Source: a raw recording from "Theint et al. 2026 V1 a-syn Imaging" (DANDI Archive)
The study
Thy1-jRGECO1a mice were injected in primary visual cortex (V1) with alpha-synuclein pre-formed fibrils, which seed aggregates, or a control solution, then imaged awake through a cranial window over the following months. The authors ask how cortical alpha-synuclein pathology affects spontaneous and visually evoked neuronal activity.

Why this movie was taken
It is one of many recordings, made to sample spontaneous activity at set times after injection. Mouse 693, awake and head-fixed, faces a black screen 6 months after injection; no visual stimulus is given. The file does not say which injection it received. Two-photon imaging of upper-layer V1. Left: jRGECO1a fluorescence in grey, brighter when neurons and their processes fire; aggregates are not reported. Right: same field, rise above each pixel's 30th percentile in this clip, black 0% to white +60%; faint flickering grain is photon noise. Pixels are 1.1 µm. The clip is 59.6 s taken from a longer recording, 150 frames about 0.4 s apart, each averaging 4 raw frames (10 Hz), so fast events are blurred. Frames were aligned in-plane; motion in depth and bleaching were not corrected. The view may be rotated or mirrored.

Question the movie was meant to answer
How much spontaneous activity is there in this field, where, and when?

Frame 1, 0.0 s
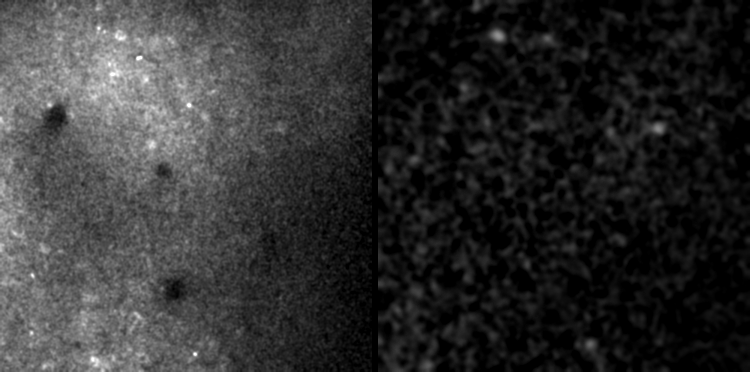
This field is upper-layer mouse V1, where Thy1-driven jRGECO1a labels mainly excitatory pyramidal neurons. When a neuron spikes, voltage-gated channels admit calcium. The sensor binds it and brightens within tens of milliseconds, then fades, with a half-decay of about 110–180 ms in four Thy1-jRGECO1a lines [PMC6181368]. A brief burst can therefore rise and largely vanish between two 0.4 s samples. Cell bodies sit in a dense neuropil of dendrites and axons, whose blended fluorescence makes the hazy background here. The round dark gaps in it are probably blood vessels crossing the plane, which lack sensor. The tiny, very bright puncta are probably jRGECO1a trapped in lysosomes, as reported in these mice [PMC6181368]; they cannot be read as alpha-synuclein aggregates. They should hardly respond to calcium, so their brightness can serve as a check on focus.

With no visual stimulus, firing should reflect recurrent cortical input, thalamic drive and arousal. The recording samples that internal activity six months after injection. Seeded aggregates could alter excitability or synapses, but this mouse's treatment is unknown.

At this moment the network is mostly quiet. A few isolated spots of roughly cell-body size exceed their own baseline, the strongest coinciding with a small bright profile in the raw image, so a few neurons have probably just fired. The neuropil shows no shared rise, which argues against a population-wide event. One frame cannot show whether these signals are rising or decaying, and the dimmer side of the field may hide weak activity.

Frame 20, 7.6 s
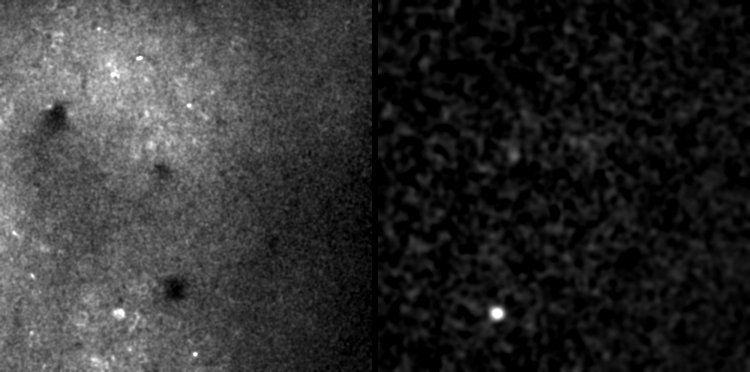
One neuron in the lower patch, near the lower vessel, is now firing strongly, probably in a burst. Its soma was near baseline at 7.2 s and rises about 70% above the surrounding neuropil within one sample. Neighbouring cells and neuropil do not brighten with it, as expected of one cell firing alone.

The largest earlier event was regional. At 1.6 s the neuropil of the lower patch rose by about 12%, against about 3% in the brighter patch, and several soma-sized signals rose with it, one at the field's lower edge reaching the top of the scale. Shared input confined to that region, bringing some cells to threshold, fits best. It was over by 2.4 s, when the brighter patch and dim side rose by only 5–7%.

Otherwise single cells took turns. The dim-side neuron active at the start had fallen silent by 0.8 s. One cell beside the small central vessel followed at 4.0 s, one in the brighter patch and one at the lower edge at 5.2 s, and another in the lower patch at 6.8 s. Activity so far is sparse, with one local coactivation and no population-wide event.

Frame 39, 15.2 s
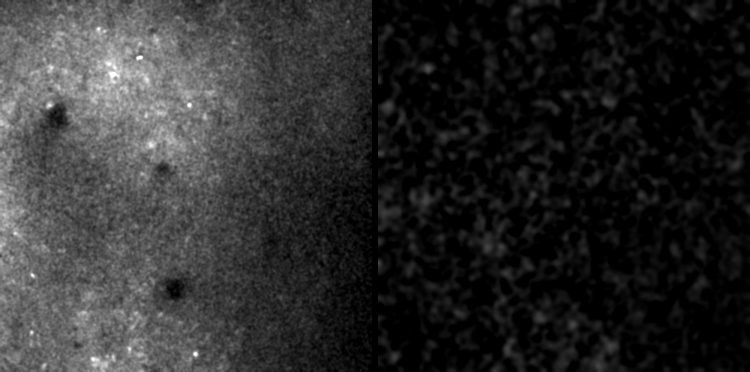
The neuron near the lower vessel has gone quiet again, and activity passes to other single cells. Its signal fell from about 70% at 7.6 s to about 18% at 8.0 s and to background by 8.4 s. That speed suits the fast calcium clearance reported for Thy1-jRGECO1a cells [PMC6181368], so a short burst remains the simplest explanation. A weaker signal returns at or beside the same soma at 13.6–14.8 s.

One neuron in the brighter patch fires repeatedly: it stands out at 8.4 s, near the top of the scale at 10.8 s, and again at 14.8 s. At 10.8 s a second cell near the patch's outer edge and a weaker one near the lower vessel brighten too.

The neuropil fluctuates by only a few per cent. It rises about 5–7% over much of the field at 10.4 s, then dips by about 5% at 11.2 and 12.4 s, and the lower patch alone rises about 6% at 13.6 s, with a few weak cells. Weak shared input, sometimes confined to the lower patch, would do this. The lysosomal puncta stay within 4% of their usual brightness through these swings, so a focus change is not needed to explain them. The network remains sparse.

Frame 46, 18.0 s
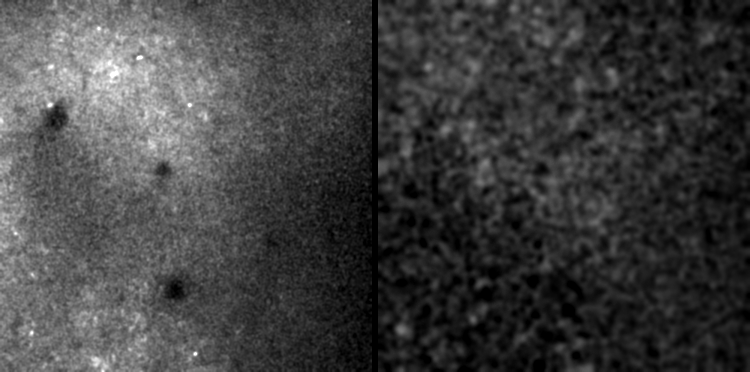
The neuropil now brightens together over much of the field, the broadest rise so far, and probably reflects shared input reaching many dendrites and axons at once. It goes from slightly below baseline at 17.6 s to about 11–12% above it at 18.0 s in the brighter patch, around the small central vessel and on part of the dim side, but only 3–4% in the lower patch. The vessels stay dark, as expected if the added light comes from sensor-filled tissue, and the unevenness argues against a simple change in laser power.

Weaker regional rises came first: about 5% in the lower patch at 16.0 s, with a similar rise on the nearby dim side, then 4–5% in the brighter patch and upper dim side at 16.8 s, both over by 17.2 s. The lower patch thus seems to receive partly separate input. The lysosomal puncta do not brighten with the broad rise, and fine structure is little changed, so a depth shift is an unlikely cause. No soma fires strongly alongside the rise, so at this moment the shared input is mostly subthreshold for these cells, or drives spikes elsewhere whose axons end here.

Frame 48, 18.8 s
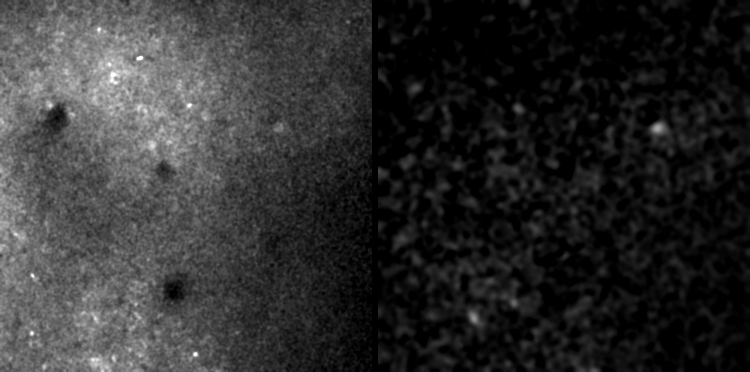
Several neurons join the broad neuropil rise, so the network becomes more coactive than at any earlier sampled moment. At 18.4 s the neuropil is still raised by about 5–9%, and about six soma-sized spots stand out: three in and around the brighter patch, one on the dim side, one in the lower patch and one near the lower edge. The shared input that first lifted the neuropil has now probably brought some cells to threshold.

By 18.8 s the neuropil is back near baseline. The cells in the brighter patch have nearly faded and the lower cell is dimmer, while the dim-side neuron holds the same rise of about 45%, with a rounded profile in the raw image. Unclamped by its surroundings, and with a sensor that should lose most of its signal within 0.4 s once spiking stops, this neuron is probably still firing.

The other cells' quick loss is what Thy1-jRGECO1a kinetics predict for a brief burst [PMC6181368]. The puncta keep their brightness as the neuropil falls, so the fall more probably reflects input withdrawing than the plane moving. Several cells brightening within one sample shows coactivation, although 0.4 s averaging cannot show millisecond synchrony.

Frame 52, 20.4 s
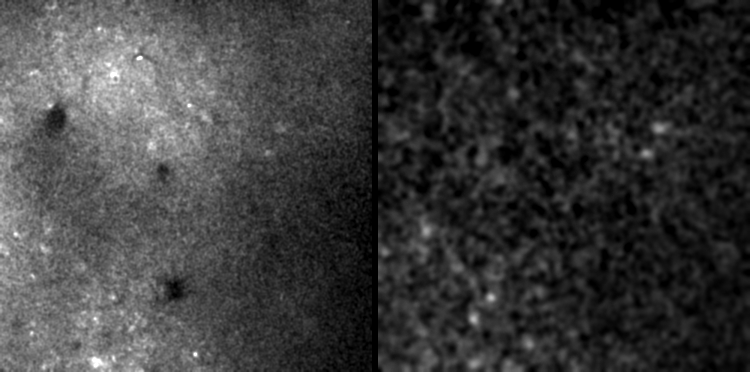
The field swings from quiet to a second broad rise, this time led by the lower half, and several cells fire with it. Neuropil sinks to about 7–8% below its usual level in the brighter patch and upper dim side at 19.2 and 19.6 s, while the lower patch barely changes. At 20.0 s the lower patch and nearby dim side are already up 6–7%, and by 20.4 s the rise covers the whole field, at 9–10% low down and 4–6% elsewhere. Shared input reaching the lower patch first would give this order. The puncta dim slightly at 19.6 s but are at normal brightness through the rise, so a returning plane is a poor explanation for it.

The dim-side neuron keeps a signal of nearly 30% through the trough, recovers to about 50% at 20.0 s, and is joined by a close neighbour at 20.4 s. Its signal outlasting the surrounding tissue supports continued firing. The lower-patch cell seen at 18.8 s also brightens again, beside another soma-sized spot and others toward the left edge and the brighter patch. A cell at the lower edge, bright at 19.6 and 20.0 s, began while the neuropil was low, so it probably fired independently.

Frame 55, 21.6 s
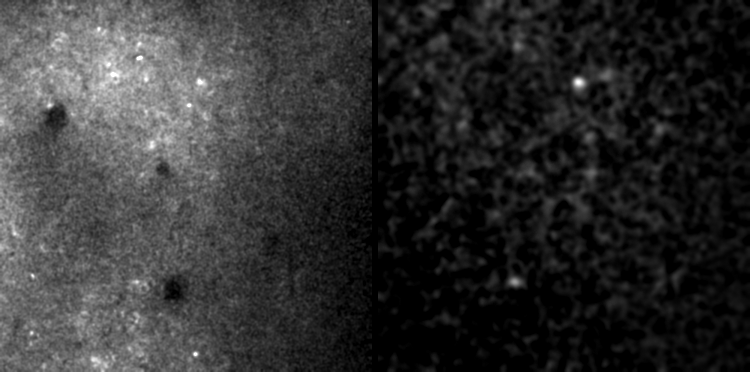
The shared rise is over, but individual cells keep firing in overlapping succession. From 20.8 s the neuropil falls back, to about 4% below its usual level in the lower patch by 21.6 s while the brighter patch stays about 4% up.

A cell in the lower patch gives a clean transient: about 27% at 20.4 s, 52% at 20.8 s, 20% at 21.2 s and nothing by 21.6 s. Its fast fall suits a burst that ended near 20.8 s, since Thy1-jRGECO1a half-decay is well under 0.4 s [PMC6181368]. A second cell toward the left edge rises and falls with it.

At the margin of the brighter patch another neuron climbs through three samples, from about 23% at 20.8 s to 48% at 21.6 s, with a matching profile in the raw image. Such a climb while the neuropil is flat or falling fits spikes still adding calcium. Its signal is elongated at first and then round, so a neighbouring cell or process probably contributes.

The dim-side neuron remains raised through 21.2 s and fades to about 22% by 21.6 s, ending some three seconds of activity. Another spot appears beside the lower vessel at 21.6 s, too recent to judge.

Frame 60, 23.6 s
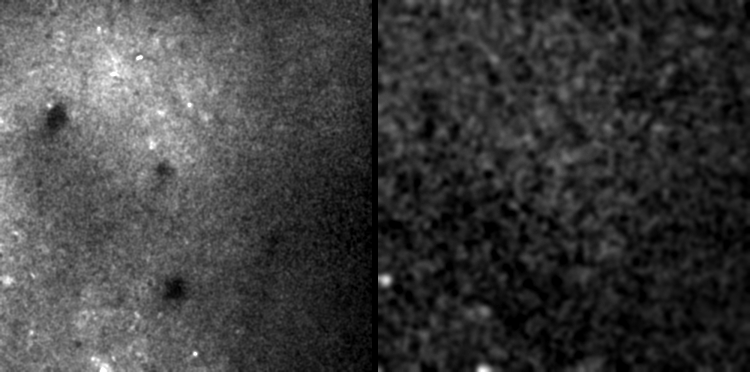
Single neurons now fire one after another, and the cell beside the small central vessel gives the clearest calcium transient so far. It is near baseline at 22.0 s and about 75% brighter at 22.4 s, where its raw profile is a ring, as expected of a soma whose nucleus holds little sensor. It is still strong at 22.8 s although the neuropil has dimmed, and only weak at 23.2 and 23.6 s. Calcium cleared with a half-decay of 110–180 ms [PMC6181368] would not stay that high for a second sample without more spikes, so it probably fired through most of this time and then stopped.

A cell at the field's edge appears at 22.8 s, peaks at 23.2 s and is still bright at 23.6 s, when another at the lower edge, faint at 23.2 s, is stronger. This staggered timing suggests independent firing.

The patch-margin cell from 21.6 s was nearly gone by 22.0 s, an ordinary end to a transient for this sensor. By 23.6 s the neuropil has risen about 8–10% over the brighter patch and dim side and 5% in the lower patch, so shared input is probably building again.

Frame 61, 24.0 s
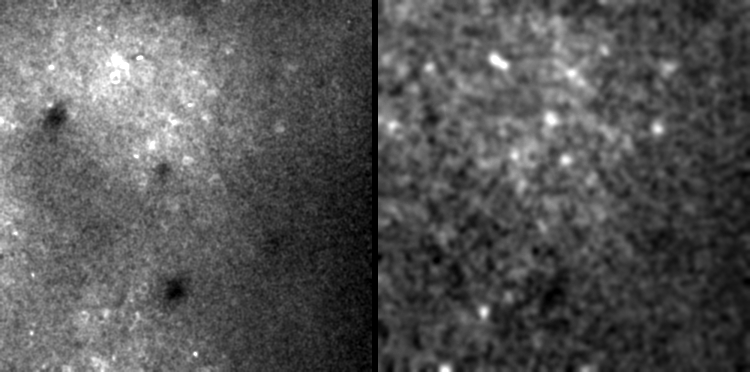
Neurons across the field now brighten together with the neuropil, in the most widespread coactivation so far. Within 0.4 s the neuropil climbs to about 23% above its usual level in the brighter patch, 21% around the small central vessel, 18–19% on the dim side and 11–12% in the lower patch. At least eight soma-sized spots stand out from it, most in and between the brighter patch and the central vessel, with others on the dim side, at the left edge and in the lower patch. Strong shared excitatory input that brings many cells to threshold gives this pattern, and their recurrent connections could amplify it.

The strongest signal in the patch, a fused pair, was only faint at 23.6 s. It may be two adjacent cells or a soma with its proximal dendrite. The dim-side neuron active earlier fires again.

The lysosomal puncta stay within 3% of their usual brightness and the vessels keep their contrast, so a focus change can account for little of a rise this large. The cell at the left edge that peaked at 23.2 s and its lower-edge companion have fallen to a weak residue, as expected 0.4 s after firing stops, which still supports their having fired separately.

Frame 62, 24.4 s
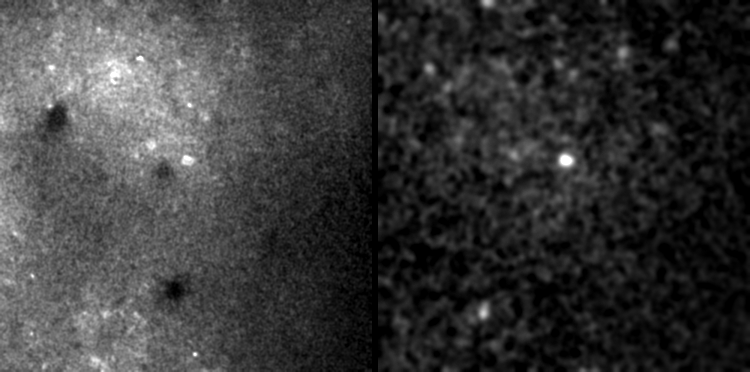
The broad coactivation ends within 0.4 s, leaving the neuron beside the small central vessel as the strongest signal. It was already raised at 24.0 s and now stands about 77% above its baseline, with a compact, bright-rimmed profile in the raw image. Its brightening while the surrounding neuropil falls from about 21% to 8% fits calcium still building up during a burst. Its position matches the cell that fired at 22.4 s, so this is almost certainly the same neuron firing again within two seconds.

The fused pair in the patch and most other spots from 24.0 s are gone or barely above their surroundings. With a half-decay of 110–180 ms [PMC6181368], a sample taken after spiking stops should keep only about a tenth to a fifth of the signal, so their joint loss fits a short shared volley. The puncta are unchanged, so nothing suggests that the plane has moved away.

A cell in the lower patch near the lower vessel holds its own rise above the falling neuropil, and two cells toward the upper dim side newly appear. Some neurons therefore fire on after the shared input has passed.

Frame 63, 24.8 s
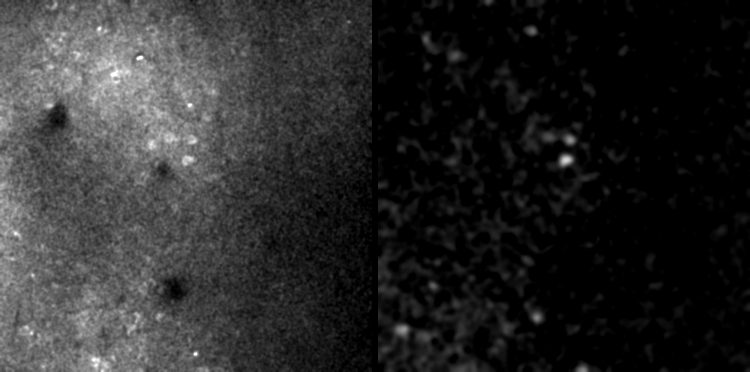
The neuron beside the small central vessel is now losing calcium, but slowly enough that it has probably fired until very recently. It drops from about 77% to 46% above baseline in 0.4 s, whereas clearance alone at the reported half-decay [PMC6181368] would leave less than 20%. Its raw profile still shows a bright rim around a darker centre, as a soma with a sensor-poor nucleus should.

An immediate neighbour rises by about 30%, with a weaker spot beside it, and other cells emerge at the lower left, near the lower vessel and in the brighter patch. At least seven cells stand out from their surroundings, almost as many as at 24.0 s, although the shared rise is gone. Activity has passed to a different set of neurons, perhaps through local excitation. Several ring-shaped somata sharpen at once, so a slight change in focus may help, but the puncta dim by only about 4% and no other structures disappear.

Neuropil has swung to about 6–8% below its usual level on the dim side while staying slightly raised in the lower patch. Withdrawal of shared drive, or inhibition following the volley, could do this. The lower-patch cell that outlasted the volley has now cleared.

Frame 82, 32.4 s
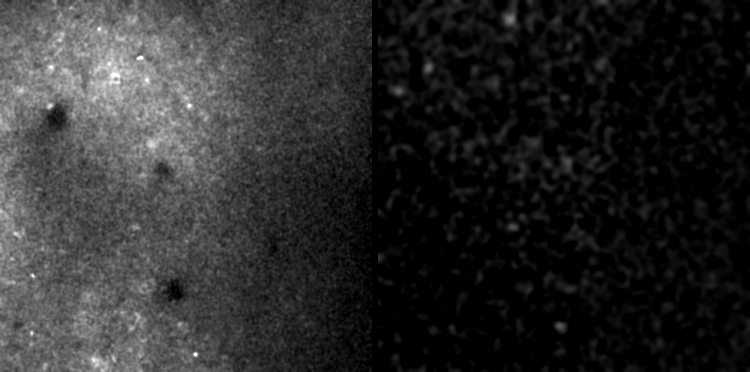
The network returns to sparse firing, but not at once: cells kept appearing for another second after the neuron beside the small central vessel began to fade. About five to seven stood out at 25.2 and 25.6 s, including its neighbour, the brighter-patch cell and two toward the lower left. The central neuron itself fell to about 14% by 25.2 s and was silent by 25.6 s, a normal end to a burst.

By 27.2 s the neuropil was 3–7% below its usual level everywhere. Single cells then took turns. One in the lower patch lit at 27.6 s, and two distant cells, near the left edge and at the margin of the brighter patch, at 28.8 s with weaker ones lower down; the two distant cells were gone by 30.0 s. The repeatedly active brighter-patch cell fired again at 30.4 s.

At 31.2 s the lower patch's neuropil rose about 10%, with a cell at the lower edge near the top of the scale and another beside the lower vessel, while the brighter patch did not change. Puncta stayed steady, so input confined to the lower patch is the likelier cause, as in the early local event of this recording. It was over in 0.4 s. By 32.4 s only a few weak spots remain.

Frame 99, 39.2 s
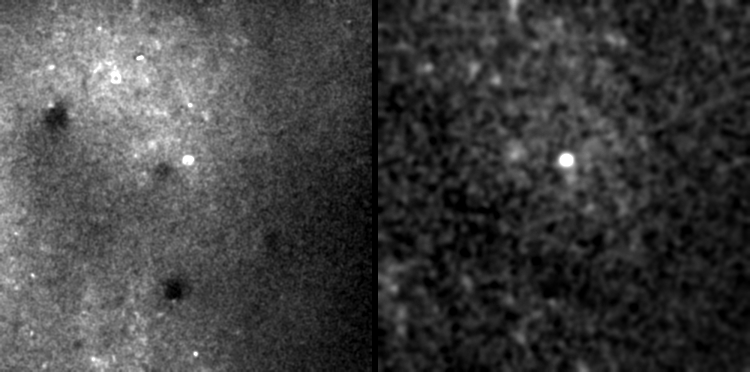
One neuron beside the small central vessel now stands far above the rest of the network, probably from a burst that loaded it with calcium. It was at baseline at 38.0 s, rose about 25% at 38.8 s before any change in the neuropil, and is now about 90% above baseline, far outshining its neighbours. It lies at the same place as the cell that burst at 22.4 and 24.4 s. In the last 0.4 s the neuropil has risen as well, by about 12% in the brighter patch and around this cell, 9–10% on the dim side and 5% in the lower patch, so a second phase of shared drive has begun just after this neuron's onset. The puncta dim by about 7%, so a slight change in focus may accompany the event, but it would not brighten the tissue like this.

Before this, the network was sparse. Several lower-patch cells brightened at 33.2–33.6 s. One beside the lower vessel climbed later, peaked at 34.4 s at about 50% and faded over the next second, a transient of its own. Two brighter-patch cells appeared at 36.0 s, one of them the repeatedly active cell, and the network then stayed quiet through 38.0 s.

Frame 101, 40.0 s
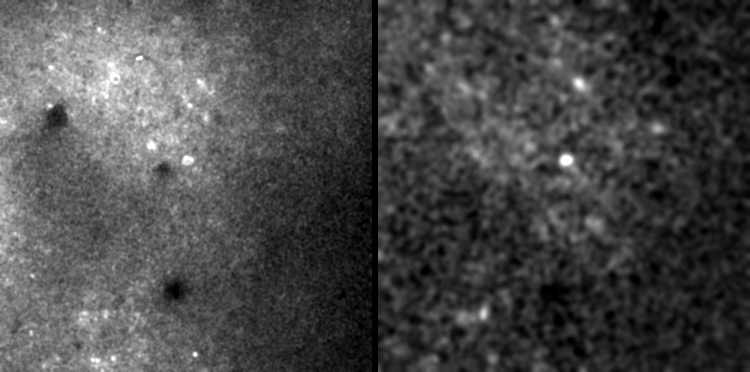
The neuron beside the small central vessel holds a high calcium load for at least 0.8 s, its most sustained strong signal so far, which makes continued multi-spike firing likely. Its soma stays about 90% above baseline through 39.6 s and is still near 80% at 40.0 s. Without new spikes the sensor should have lost most of this in one sample [PMC6181368]. The bright spot is slightly smaller by 40.0 s, so the rate may be dropping.

Shared drive grows around it. The neuropil now stands about 14–16% above its usual level in the brighter patch and around the central vessel and about 8–12% in the lower patch and on the dim side, all higher than or equal to 39.2 s. Other cells join in turn: two or three in the brighter patch and its outer margin at 39.6 s, then the patch-margin neuron, the dim-side neuron and a lower-patch cell near the lower vessel at 40.0 s. These last three also fired during the active period at 18–25 s, so the same neurons seem to be recruited again.

The puncta, dim by about 9% at 39.6 s, are back to normal at 40.0 s, when the neuropil peaks, so focus changes do not explain the rise.

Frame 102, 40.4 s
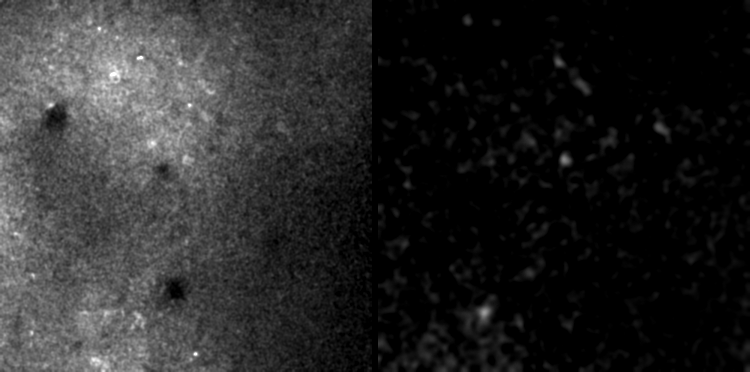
The neuron beside the small central vessel is now down to a moderate signal, as expected once its strongest firing ends and pumps clear the ion. It drops from about 80% to 28% above baseline in 0.4 s and is only a pale profile in the raw image, yet it remains above its surroundings. At the reported half-decay of 110–180 ms [PMC6181368], clearance alone would leave about 10–15%, so a few spikes have probably continued.

The shared drive withdraws at the same moment. Neuropil falls from about 15% above to 4% below its usual level in the brighter patch and to 6–8% below on the dim side, while the lower patch stays near baseline. The puncta dim by about 8%, so a slight focus change may exaggerate the fall, though it could not hide so large a swing in the neuropil.

Cells outlast this withdrawal. The dim-side neuron keeps about 30%, and the lower-patch cell near the lower vessel is still bright. The patch-margin cell fades to a weak, elongated streak, perhaps its process. Persistent signals over a falling background are better evidence of spiking than the shared peak itself.

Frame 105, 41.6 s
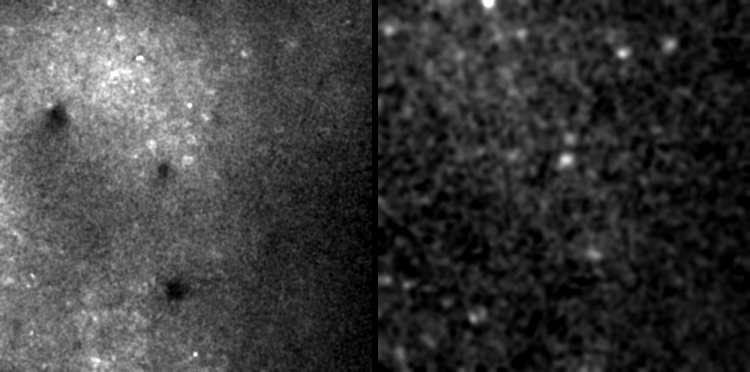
The neuron beside the small central vessel is still active: after holding about 28–30% above its surroundings at 40.4, 40.8 and 41.2 s, it strengthens to about 43% by 41.6 s. Calcium cleared at the reported speed [PMC6181368] could not hold a plateau for over a second, so spikes must have continued and then increased. A neighbour brightens beside it.

Many other cells join. About eleven soma-sized signals stand out at 41.6 s, more than at any earlier sampled moment, in the brighter patch, on the upper dim side, at the left edge and in the lower patch. A cell at the field's upper margin, about 23% up at 41.2 s, is now strongest, a rise over two samples that fits a real transient. Two cells on the upper dim side, also seen at 24.4 s, fire again. The dim-side neuron active since 40.0 s stays raised through 41.2 s and then fades.

Neuropil recovers to about 8–11% above its usual level around the brighter patch and central vessel and 5–6% elsewhere. The puncta are normal, so this is probably a renewed wave of shared input, weaker in the neuropil than at 24.0 s but reaching more cells in this plane.

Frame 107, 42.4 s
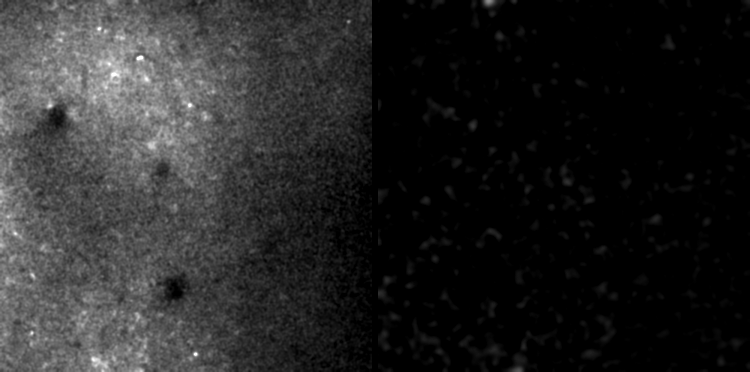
The active phase closes, and the network drops to one of its quietest sampled states. At 42.0 s about six cells still stand out, in the brighter patch, on the dim side, at the left edge and in the lower patch, with neuropil up a few per cent. By 42.4 s the neuropil is 6–9% below its usual level in the brighter patch and on the dim side and 3–5% below in the lower patch, and almost no soma stands out. Withdrawal of shared input would lower firing and neuropil calcium together. The puncta keep their normal brightness, which argues against a loss of focus or of laser light.

The neuron beside the small central vessel goes from about 43% to 9% above its surroundings between 41.6 and 42.0 s. That is close to what clearance alone predicts for this sensor [PMC6181368], so its renewed firing probably stopped within one sample. The cell at the upper margin fades in steps over the same second, from about 78% to 53% and then 28%, slower than pure clearance, so it probably fired a little longer. A neighbour of the central neuron remains weakly raised at 42.0 s and is silent by 42.4 s.

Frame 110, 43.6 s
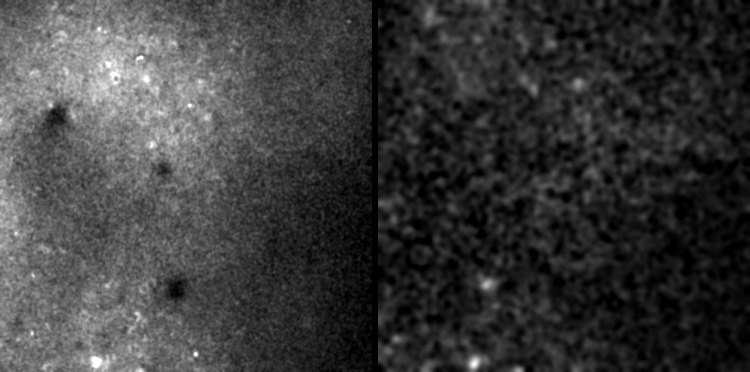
The field passes from an even deeper trough into a broad, modest neuropil rise, as if shared input withdrew and then returned. By 43.2 s neuropil is 12–14% below its usual level in the brighter patch, around the central vessel and on the upper dim side, and about 7% below on the lower dim side, while the lower patch loses only 2–4%. Within the next 0.4 s it is 4–8% above everywhere.

The lysosomal puncta show normal brightness at the trough and dim by about 5% during the recovery, so neither lost focus nor lost excitation explains the fall, and refocusing does not explain the rise. Neuropil calcium itself probably sinks when many axons and dendrites fall silent together. The trough follows a strong active phase, so synaptic depression or inhibition could contribute, but neither is reported here.

A cell at the lower edge, already about 14% up at 43.2 s, reaches 25% with a compact bright raw profile; its earlier start favours firing. Another lower-patch cell, near the lower vessel, brightens with the neuropil, and the patch-margin neuron does so weakly. A spot toward the left edge at 42.8 s, alone in an otherwise silent field, was gone by 43.2 s, as a brief transient would be.

